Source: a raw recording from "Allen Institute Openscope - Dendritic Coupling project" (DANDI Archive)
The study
Awake head-fixed mice, free to run on a wheel, watch Gabor-patch sequences and natural movies whose habitual patterns are violated in later sessions. A dual-beam two-photon mesoscope images two depths of a visual area at once, to test ideas about predictive coding in pyramidal neurons.

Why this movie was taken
It is one of many recordings, an excerpt not chosen for what it shows, so it may be uneventful. Female mouse 647715 (Rbp4-Cre;Camk2a-tTA;Ai93, 156 days), lateromedial visual area; GCaMP6f in layer 5 pyramidal neurons, brighter when calcium rises. Left: nominal 45 µm, aimed at apical dendrites. Right: nominal 352 µm, aimed at cell bodies. Contrast is fixed but set separately per panel (gamma 0.7); a bright cell can ghost at the same spot in the other panel. Motion-corrected and denoised by the authors; 3 raw frames (9.5 Hz) averaged per frame, about 0.31 s each, 0 to 50.11 s, so fast events are blurred. Scale not recorded; orientation may be rotated or mirrored. Stimuli: 'Touch of Evil' reversed then forward 0.7-9.7 s; 'flower' forward then reversed 10.7-19.8 s; 'worms' reversed 20.8-29.8 s; 'worms' forward 30.8-39.8 s; 'flower' reversed 40.8-49.8 s; blank screen between. Recorded running speed 0 cm/s throughout.

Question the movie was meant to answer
Does coupling between apical dendrites and somata depend on how well visual input matches predictions?

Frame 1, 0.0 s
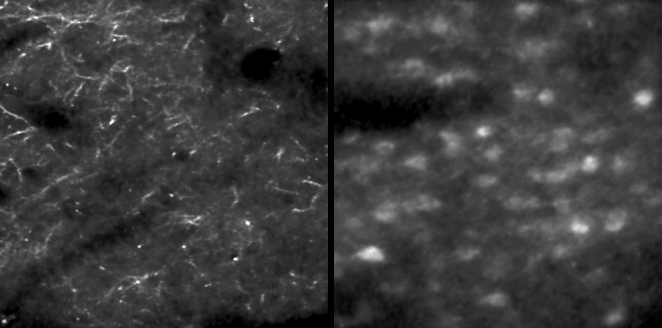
Layer 5 pyramidal neurons span the cortical depth, and this recording samples them at two levels. Near the surface, thin branching segments and bright puncta are stretches of apical tuft dendrite, where feedback from higher areas and thalamus is known to arrive. In the deeper plane, blurred rounded patches are mostly cell bodies, which integrate tuft, basal and perisomatic input and fire the output spikes. Dark gaps without GCaMP6f are probably blood vessels. In other work, back-propagating spikes invade the tuft, while dendritic calcium spikes can drive somatic bursts. The experiment asks whether this two-way coupling changes when movies match or violate what the mouse has learned to expect. Which tuft branch belongs to which soma cannot be traced here.

The mouse is awake and stationary before a blank screen, with the first clip due at 0.7 s, so this frame gives a pre-stimulus reference. A few somata, including a compact one below the large deep vessel, outshine many dim neighbours, and some tuft segments stand out from a faint meshwork. They may hold raised calcium from recent spiking, but stronger indicator expression or better focus would look the same; only change over time can separate these.

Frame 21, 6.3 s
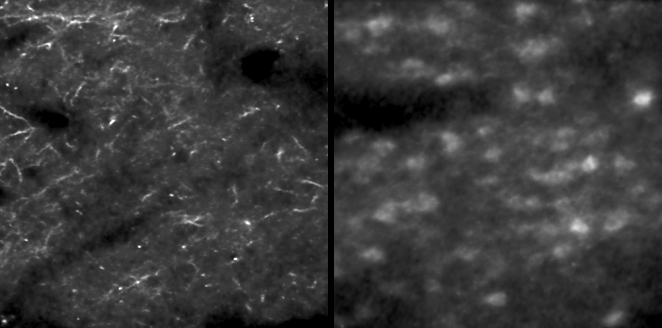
Individual layer 5 neurons fire in brief, separate episodes as the 'Touch of Evil' clip plays, with no population-wide surge. The compact soma below the large vessel dims by 0.3 s and stays dim, so its initial brightness was largely recent spiking rather than expression. A soma near the deep plane's lower-left corner becomes intense at 0.3 s, before the clip starts at 0.7 s, so the clip cannot have started that activity; it falls close to its neighbours by 2.2 s as calcium is cleared. The strongest burst during the clip comes from a central soma, intense at 2.5-2.8 s and about two-thirds cleared by 3.2 s. One soma beyond the vessel's tip then fires at 4.7-5.0 s, and one near the right edge peaks at 5.4 s and is fading now.

In the tuft, many separated segments light up at 3.2 s. Those in the lower half lose half or more of their signal by 3.5 s, while those higher up are mostly still bright, and all are near baseline by 4.1 s. Synchrony within each set suggests branches sharing a widespread event, either a back-propagating burst or a dendritic calcium spike, and the staggered decay hints at two neurons. They follow the central soma's peak by about half a second, which does not favour it as their parent.

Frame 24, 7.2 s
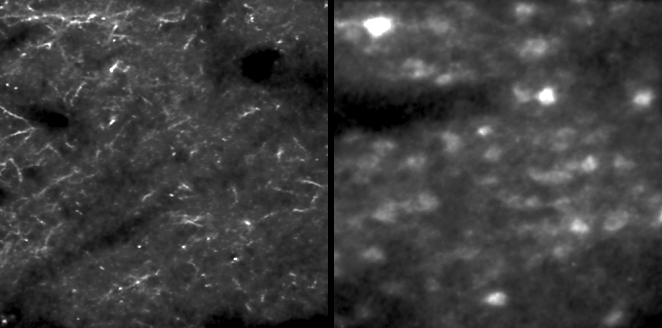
Several layer 5 neurons fire within about 0.6 s of each other, a tighter cluster than any so far, yet most neighbours stay quiet, so this is a sparse ensemble rather than a population surge. A soma near the bottom of the deep plane starts to rise at 6.6 s, peaks at 6.9 s and is already fading at 7.2 s, as expected for a short burst followed by calcium clearance. The soma in the upper-left corner and one beyond the vessel's tip begin at 6.9 s and are much brighter by 7.2 s, probably through continued spiking. The latter's adjacent neighbour barely changes, which argues against shared focus or illumination shifts. A small soma below the vessel's tip joins at 7.2 s.

In the tuft, only a few short segments brighten, one near the top edge from 6.6 s and others by 7.2 s, and none can be assigned to these somata. The strong somatic events thus have no widespread tuft counterpart here; weak back-propagation or tufts outside this field could explain that. A shared movie feature may recruit these cells, but one presentation cannot exclude spontaneous coincidence.

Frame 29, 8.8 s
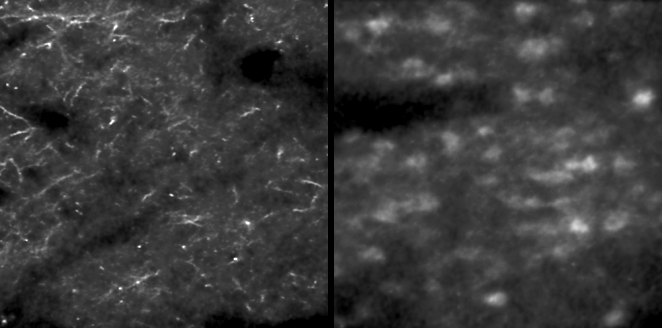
The sparse ensemble breaks up as its layer 5 neurons stop bursting one by one. The upper-left soma stays very bright until 7.6 s, has lost about two-thirds of its signal by 8.2 s and is close to its neighbours by 8.8 s, while the soma beyond the vessel's tip already dims at 7.6 s and keeps fading. The small soma below the tip peaks later, at 7.6-7.9 s, then falls. These declines over about a second fit calcium extrusion and GCaMP6f unbinding once spiking slows; the staggered peaks suggest each cell's own input sets when it stops. The bottom soma dips at 7.6 s and climbs back almost to its first peak by 8.2 s, so it probably fires a second burst before losing half its signal by 8.8 s.

In the tuft, the upper-left segment active at 7.2 s fades by 7.6 s, while a segment nearer the top and the neighbouring long branch brighten together at 7.6-7.9 s, which suggests a shared event. It overlaps both the small soma's peak and the end of the upper-left soma's burst, so timing alone cannot name a parent.

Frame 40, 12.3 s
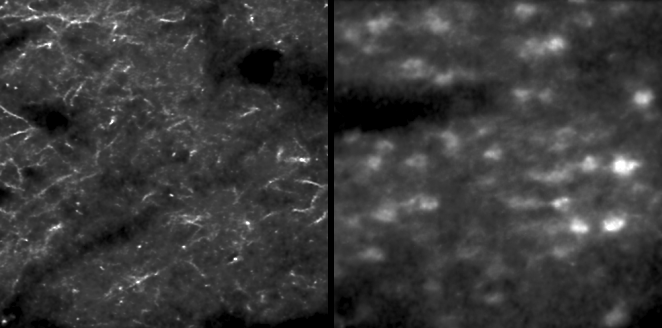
A new sparse ensemble of layer 5 neurons fires about 1.6 s into the 'flower' clip, too late for a simple onset response, so evolving image content or spontaneous drive is more likely. By 12.3 s two somata toward the right edge have brightened strongly from dim levels at 12.0 s, joined by one near the top. The lower of the pair had a dark-centred ring, consistent with nucleus-excluded GCaMP6f, which now glows intensely, probably after a burst.

Isolated firing came first. The bottom soma, still bright at 9.5 s, fades by 10.1 s. One of the pair beyond the vessel's tip starts rising at 9.5 s, peaks at 9.8 s as the screen goes blank and recovers by 10.7 s, so the clip's last images may have driven it. A soma on the vessel's lower margin peaks at 11.0 s, early enough to be a single cell's onset response, and a triangular one beside the new ensemble fires at 11.7-12.0 s.

In the tuft, a thin streak near the right edge and a short lower-left segment brighten at 12.3 s. The streak lies almost over the brightest soma, but other equally bright somata leave no such mark in the upper plane, so it is more likely dendritic calcium than bleed-through. Neither dendrite can be assigned to a parent yet.

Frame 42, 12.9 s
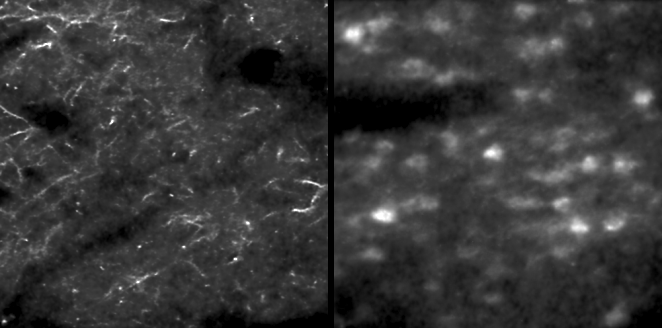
Activity passes from one sparse layer 5 group to another as the 'flower' clip continues. Three well-separated somata, in the upper-left corner, near the centre and lower left, are close to baseline at 12.6 s and all intense by 12.9 s, so each probably began a burst within about 0.3 s. Meanwhile the brightest soma near the right edge holds until 12.6 s, then falls sharply, and the other member of that pair loses more than half its signal, as expected when spiking stops and calcium is cleared. The cell near the top peaks briefly at 12.6 s. The upper-left soma firing now is not the one that fired during the first clip, which lies beside it and stays quiet, so neighbouring cells here are recruited independently.

In the tuft, a long, bent branch near the right edge brightens along its length at 12.9 s. No bright soma lies at that spot in the deeper plane, so this is probably genuine dendritic calcium, though its parent is unknown. The thin streak and the lower-left segment that lit up at 12.3 s have both faded by 12.9 s, along with the first group of somata. That fits dendrites belonging to those cells, but does not say which dendrite belongs to which.

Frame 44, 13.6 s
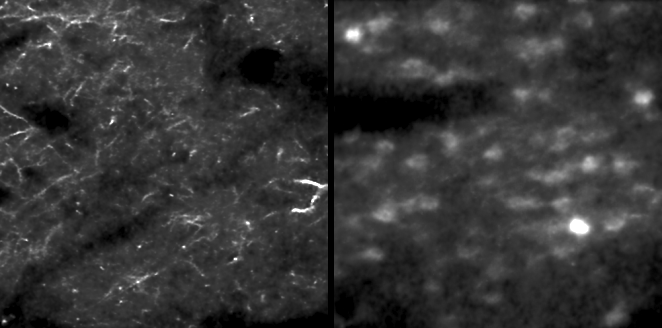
A stretch of tuft dendrite enters a much larger calcium event while somatic activity narrows to fewer cells. The bent branch near the right edge, already active at 12.9 s, intensifies along its whole visible length by 13.2 s and remains very bright at 13.6 s. This is too extended for single-synapse calcium, so a dendritic calcium spike or strong back-propagating burst is more likely. A faint matching trace in the deeper plane is probably bleed-through.

The central and lower-left somata fade by 13.2 s, while the upper-left soma peaks then and is dimming by 13.6 s. A compact soma in the right-hand group, bright from the start and only slowly rising until now, becomes intense at 13.2 s and stays so at 13.6 s, suggesting a burst. It lies away from the branch, so ghosting cannot explain its rise. Both this soma and the upper-left one overlap the dendritic event, so timing cannot identify the parent.

A scatter of short tuft segments and puncta in the lower half brightens only at 13.2 s and is nearly gone by 13.6 s. They fade together while the bent branch persists, so they probably report a second, briefer dendritic event, perhaps in another neuron; bleed-through from the soma, still intense, would not fade.

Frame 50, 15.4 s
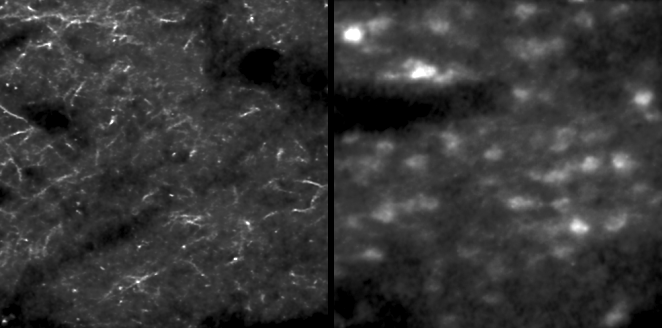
The large dendritic calcium event ends, and after a few isolated bursts the layer 5 somata form a new sparse group. The bent tuft branch loses most of its signal by 13.9 s and stays dim, while the right-hand soma fades more gradually and keeps some signal at 15.4 s. Thin dendrites probably clear calcium quickly because of their high surface-to-volume ratio, although continued somatic spiking could also explain the difference.

Isolated somata fire in between: one near the lower-right corner peaks at 14.5 s, then one in the right-hand group and one near the top at 14.8 s. A short upper-left tuft segment rises over the same 14.5-14.8 s as the top soma, a single coincidence. Then the upper-left soma, near baseline since 14.5 s, and a soma on the large vessel's upper margin both brighten sharply by 15.4 s.

The bent branch does not rise with the upper-left soma this time. That weakens the case for this soma being its parent, but does not exclude it, since a somatic burst may fail to invade the tuft strongly; in primary visual cortex about 40% of layer 5 somatic events were not seen in the tuft [PMC6974354].

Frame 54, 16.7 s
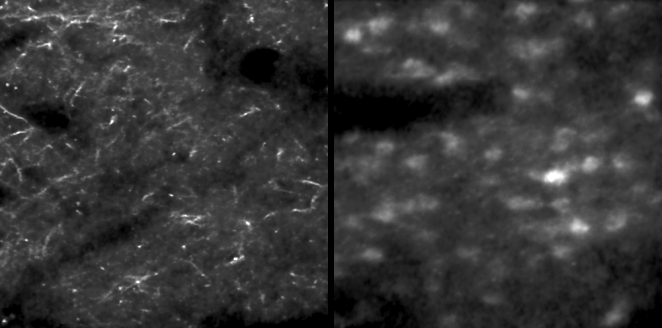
The sparse group that formed at 15.4 s disbands within about a second, and activity passes to a single soma. The two cells that brightened together stop separately: the soma on the vessel's upper margin already fades at 15.8 s and nears its neighbours by 16.1 s, whereas the upper-left soma peaks at 15.8 s and declines stepwise to 16.7 s. The upper-left cell probably kept spiking longer, since its signal was still rising as the other fell. One soma in the right-hand group then rises at 16.4 s and is the brightest by 16.7 s, with its neighbours little changed, as expected of its own burst.

In the tuft, a short segment near the top brightens at 15.8 s, during the upper-left soma's peak. It lies away from that soma's position, so bleed-through is unlikely, but a single overlap cannot establish parentage. A small tuft spot in the lower half brightens at 16.7 s, possibly local synaptic calcium. The bent branch stays dim throughout, so this second upper-left burst ran its course without a large event there.

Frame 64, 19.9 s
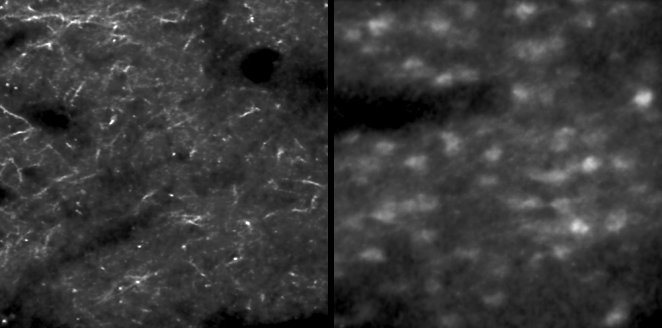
Layer 5 output thins to one or a few strongly active somata at a time as the 'flower' clip ends. The right-hand soma that was brightest at 16.7 s is near its neighbours' level by 17.3 s, so its burst was short. The triangular soma just below it flares at 17.6 s and is back near baseline by 18.3 s, while a central soma rises modestly, peaking at 18.0 s. A lower-left soma then brightens at 18.9 s, dims by 19.2 s and has almost faded at 19.9 s. This sequence could reflect different image features driving different cells, or simply spontaneous firing; one pass cannot tell.

The tuft shows no large event: the bent branch does not reactivate, and the lower-half spot is gone by 17.3 s. Two neighbouring short segments near the centre brighten at 17.6-18.0 s, together with the triangular and central somata, and all four had also brightened near 12.0 s. The repeat makes a link plausible, but with both somata active each time it cannot say which one.

At 19.9 s, just into the blank, there is no clear offset response. Somata at the right edge and lower right stay bright throughout, which suggests strong expression or steady firing rather than discrete bursts.

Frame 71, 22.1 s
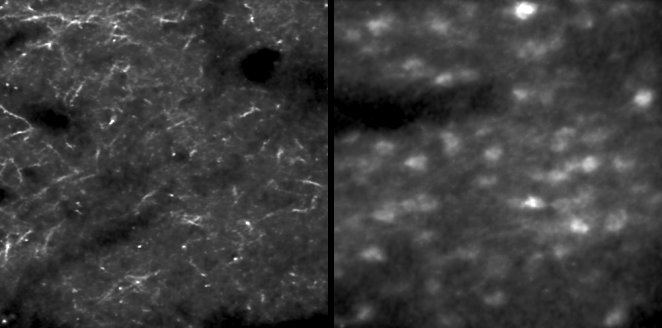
Layer 5 output pauses through the blank and into the start of the 'worms' clip, then a few separated neurons fire. From 19.9 to 21.4 s no soma or tuft branch shows a clear new event, so the clip's onset at 20.8 s evokes no immediate population response here. By 21.7 s a soma at the deep plane's top edge is intense, and it stays so at 22.1 s, suggesting a burst begun within about 0.3 s and probably continued spiking. A soma near the lower-left corner rises modestly alongside it. Another in the right-hand group rises slightly at 21.7 s and strongly by 22.1 s. This delay of nearly 1 s fits evolving image content or spontaneous drive better than an onset response.

In the tuft, several neighbouring segments at the left edge brighten together at 22.1 s, suggesting an event shared by branches of one neuron. No active soma lies at that spot in the deeper plane, so bleed-through is unlikely. The lag behind the top-edge soma does not favour it as parent, but the rising right-hand soma overlaps in time, and timing alone cannot assign these branches.

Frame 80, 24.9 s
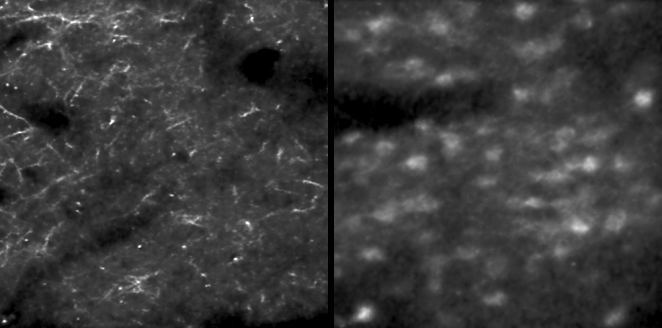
Layer 5 firing stays sparse and unsynchronised as the 'worms' clip continues, with single cells taking turns. The top-edge soma is close to its neighbours by 22.7 s, so its burst was brief. The right-hand soma peaks at 22.4 s, is still intense at 22.7 s, then declines over about a second as spiking stops and calcium is cleared. A small cell above it flares at 22.4 s and is already dimmer at 22.7 s. After a near-silent moment at 23.3 s, a small soma below the vessel's tip fires briefly at 24.0 s. The lower-left corner soma, only modestly active at 22.1 s, begins a stronger rise at 24.6 s and is the most prominent new event by 24.9 s.

In the tuft, the left-edge segments peak at 22.4 s, dim at 22.7 s and are near baseline by 23.0 s. They decline faster than the right-hand soma, which thin dendrites' rapid clearance could explain, and almost in step with the small cell above it. That cell is therefore the closer match in time, but one coincidence across a wide lateral distance cannot establish parentage. No comparably large tuft event accompanies the corner soma's rise, so its output has no visible dendritic partner here.

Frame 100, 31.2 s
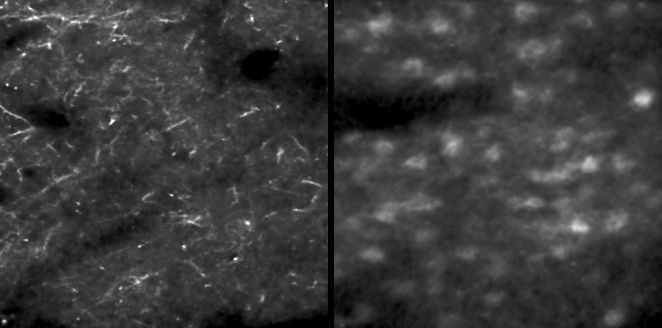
Layer 5 somata in view become nearly silent while a tuft branch undergoes a large calcium event. The lower-left corner soma, intense at 24.9 s, has faded by 25.8 s, and a soma below the large vessel fires briefly at 24.9-25.2 s. From 26.8 s a branch in the tuft's upper-left corner brightens, flares along a long stretch with a side branch at 27.1 s, and is back near baseline by 28.0 s. That extent suggests a dendritic calcium spike or strong back-propagating burst rather than input at one synapse. The deeper plane beneath does not follow it, arguing against bleed-through. One soma near an end of the branch rises modestly at 26.5-26.8 s, just before the branch peaks, but no soma in view clearly bursts with it. In primary visual cortex almost every layer 5 tuft event is also seen in its soma [PMC6974354], so a parent outside this field is more likely than a dendrite spiking alone.

Neither the end of reversed 'worms' nor the first 0.4 s of the forward version evokes a population response. Some somata slowly dim while neighbouring cells and tuft segments sharpen, probably partly from slight focal drift.

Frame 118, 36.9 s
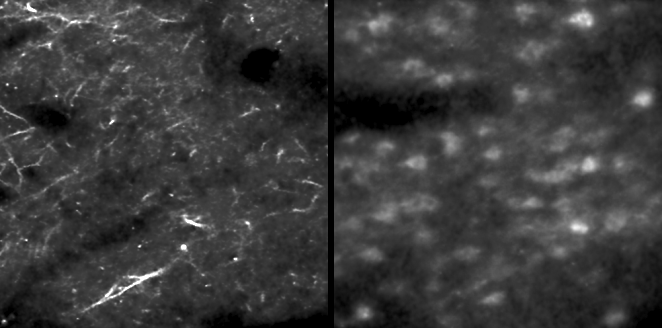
Layer 5 tuft dendrites become markedly active during forward 'worms', with four separate events in about five seconds, while somata mostly fire one at a time. Lower-half segments flare together at 31.8 s, and a different set, higher up, does so at 33.4-33.7 s. Both sets lit up at 3.2 s but now fire well over a second apart, so they probably belong to two neurons. An upper-left branch flares at 35.9-36.2 s and fades by 36.6 s, again without a burst in the soma beneath. At 36.9 s a long forked branch, a short segment and a round spot in the lower half all become intense. Their synchrony suggests one neuron's dendritic calcium spike or back-propagating burst; the spot may be an ascending dendrite in cross-section.

Among the somata, two in the right-hand group brighten at 32.1-32.5 s, a lower-left one at 33.1 s, and another right-hand one at 33.4 s. A soma below the vessel is intense at 35.0 s, and as it fades at 35.9 s a central soma rises. By 36.9 s three widely separated somata, near the top, bottom and lower-left corner, are active. Any of them overlaps the forked event, so parentage stays open. The left-edge segments' slower rise may still be focal drift.

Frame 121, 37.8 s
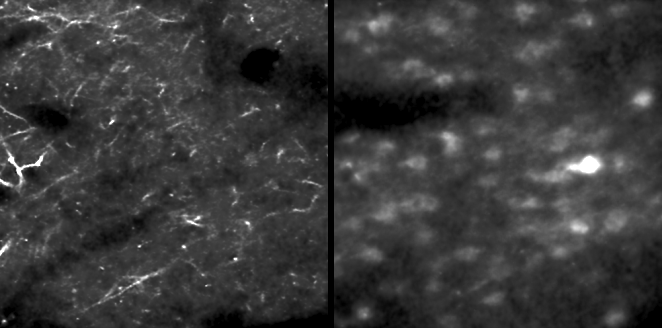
Tuft dendrites reach their widest activity so far as three events overlap, so several layer 5 neurons probably have dendritic calcium spikes or back-propagating bursts within a second. The forked lower branch peaks at 37.2 s and has lost most of its signal by 37.8 s; the short segment and round spot fade with it, supporting a shared event. A faint streak at its position in the deeper plane at 37.2 s is probably bleed-through. At 37.2-37.5 s a scatter of short segments in the upper half also flares, then dims by 37.8 s. The top soma fades on a similar schedule, but so do other cells, so parentage stays open.

The left-edge fork then enters a large calcium event, beginning at two spots at 37.5 s and filling the visible branches by 37.8 s, too abruptly for focal drift. This fits a dendritic spike or back-propagating burst, perhaps preceded by local input. A soma in the right-hand group brightens in step and becomes intense. Near 22 s it was mainly other left-edge segments and a different right-hand soma that fired together, so this is not a repeated pairing, and the wide lateral separation makes shared parentage doubtful.

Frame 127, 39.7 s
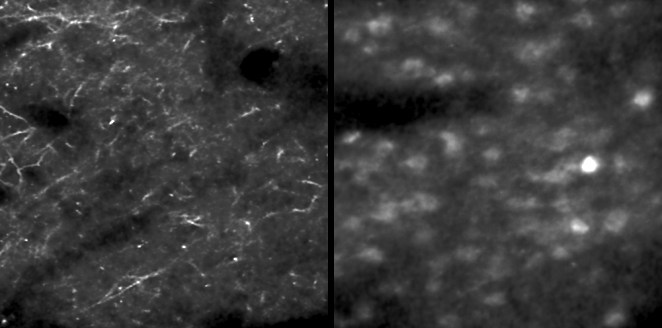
The left-edge dendrites end their calcium event while a strongly active right-hand soma clears more slowly. The left-edge fork stays intense through 38.4 s, drops steeply by 38.8 s and is thin and dim by 39.1 s. A separate segment lower on the same edge fades with it, which supports an event shared by one neuron's branches. The soma is largest and brightest at 38.1-38.4 s, then shrinks in apparent extent but remains intense at 39.7 s, so calcium is falling from a high level, perhaps with some continued spiking; display saturation hides its true peak.

A tapered patch touching this soma also dims sooner than the cell body. It glowed brightly and compactly at 22.4 s with little change in the soma, so it is probably a neighbouring cell rather than this soma's dendrite, and says nothing about how its dendrites clear calcium. Thin dendrites may still clear faster than a soma, so the left-edge fork's earlier fading does not rule out a shared parent, although the wide separation makes one doubtful.

Elsewhere the lower-left corner soma goes quiet by 38.4 s. A soma on the large vessel's lower margin brightens from 39.1 s; tuft dendrite over the same spot stays unchanged, so this is its own firing rather than bleed-through.

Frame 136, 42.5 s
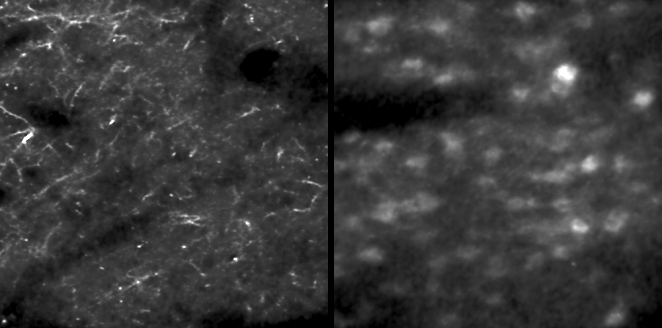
Layer 5 output falls nearly silent through the blank and the onset of reversed 'flower' at 40.8 s, then one soma bursts, again too late for a simple onset response. The right-hand soma dims quickly until about 41.0 s, then holds a modest level, as expected once strong spiking stops. The patch below the large vessel also fades. A soma beyond the vessel's tip rises faintly at 42.2 s and is intense by 42.5 s. The ring-shaped cell touching it brightens slightly, either firing weakly or picking up its neighbour's glow.

In the tuft, a short, thick segment at the left edge brightens at 42.2 s and more at 42.5 s, while the lower fork active around 38 s stays dim. This restricted rise suggests local synaptic input or a local dendritic spike rather than the earlier branch-wide event. No bright soma lies beneath it, so bleed-through is unlikely. It overlaps the distant soma's burst, but timing cannot link them.

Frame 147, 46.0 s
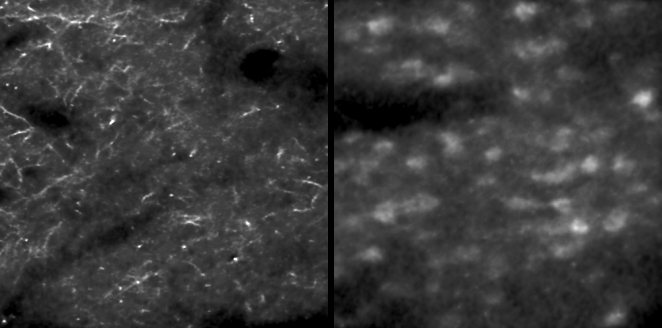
Layer 5 output passes through single cells again as reversed 'flower' continues. The soma beyond the vessel's tip loses about half its signal by 43.2 s and most of it by 43.8 s; the ring-shaped cell touching it dims too, so its glow may have been partly borrowed. The top-edge soma is then intense at 43.8-44.1 s and still fading at 44.8 s, when a lower-left soma and one in the right-hand group brighten modestly. By 46.0 s no cell is clearly bursting.

In the tuft, the thick left-edge segment is already dim at 43.2 s, a brief, confined event consistent with local dendritic activity. A few short segments and spots in the lower half brighten at 43.8 s and fade by 44.4 s, alongside the start of the top-edge soma's burst. Their parent stays unknown: this is a different cell from the top soma active at 36.9 s, and the top-edge soma's own burst near 22 s had no such counterpart. If it is the parent, its bursts reach these branches only sometimes, as expected for incomplete back-propagation.

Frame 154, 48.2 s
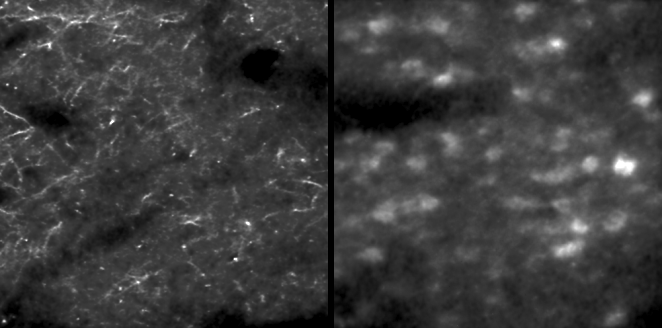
Layer 5 output stays quiet until 47.6 s, then a sparse group forms about 7 s into reversed 'flower', and two of its cells are ones that fired 1.6-1.9 s into forward 'flower', near 12.3 s. A soma near the right edge goes from dim to intense by 47.9 s and holds at 48.2 s, and a soma near the top follows at 48.2 s. In a 9 s clip run backwards, nearly the same images are now on screen, so shared image content explains the return of these cells better than chance, whichever order the images come in. The rounded neighbour barely changes, which rules out a focus shift. One soma low in the right-hand group also brightens, with a smaller rise on the vessel's upper margin; neither fired near 12.3 s.

In the tuft, the short lower-left segment that fired at 12.3 s brightens at 47.9 s, again with the right-edge soma, and is dimmer at 48.2 s. The deeper plane beneath is unchanged, so this is dendritic calcium. The repeat makes a shared parent plausible despite the wide separation, though two neurons driven by one image would look alike. The thin streak near the right edge also returns, but only at 48.2 s, after the soma below is already intense, so it is not simple bleed-through. No large tuft event occurs.

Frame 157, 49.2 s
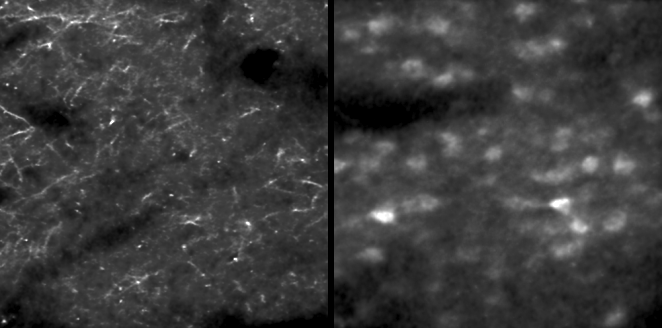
Activity passes from one sparse layer 5 group to another while reversed 'flower' is still playing. The right-edge soma has already dimmed by 48.5 s and is close to its rounded neighbour by 48.8 s. Its two lobes fade together, which favours one cell without excluding a co-active pair. The top soma instead peaks at 48.5 s, then clears, so the first group's cells stop separately.

The triangular soma in the right-hand group, dim at 48.5 s, is intense by 48.8 s and slightly weaker at 49.2 s. In forward 'flower' it began firing at 11.7 s, just before the right-edge and top somata; now it fires just after them, the reversal expected if each cell follows its own image as the clip runs backwards. A lower-left soma begins at 48.8 s and is brighter still at 49.2 s, probably through continued spiking; it fired at 12.9 s in the forward clip, so it does not fit this mirror order. A small central soma rises only modestly, peaking at 48.8 s.

The tuft shows no large event. The short lower-left segment is back at baseline by 48.5 s, sooner than the right-edge soma, while the thin streak near the right edge lingers weakly. The triangular and lower-left somata's bursts lack any strong visible dendritic counterpart, so either their tufts lie outside this field or back-propagation into them is weak.

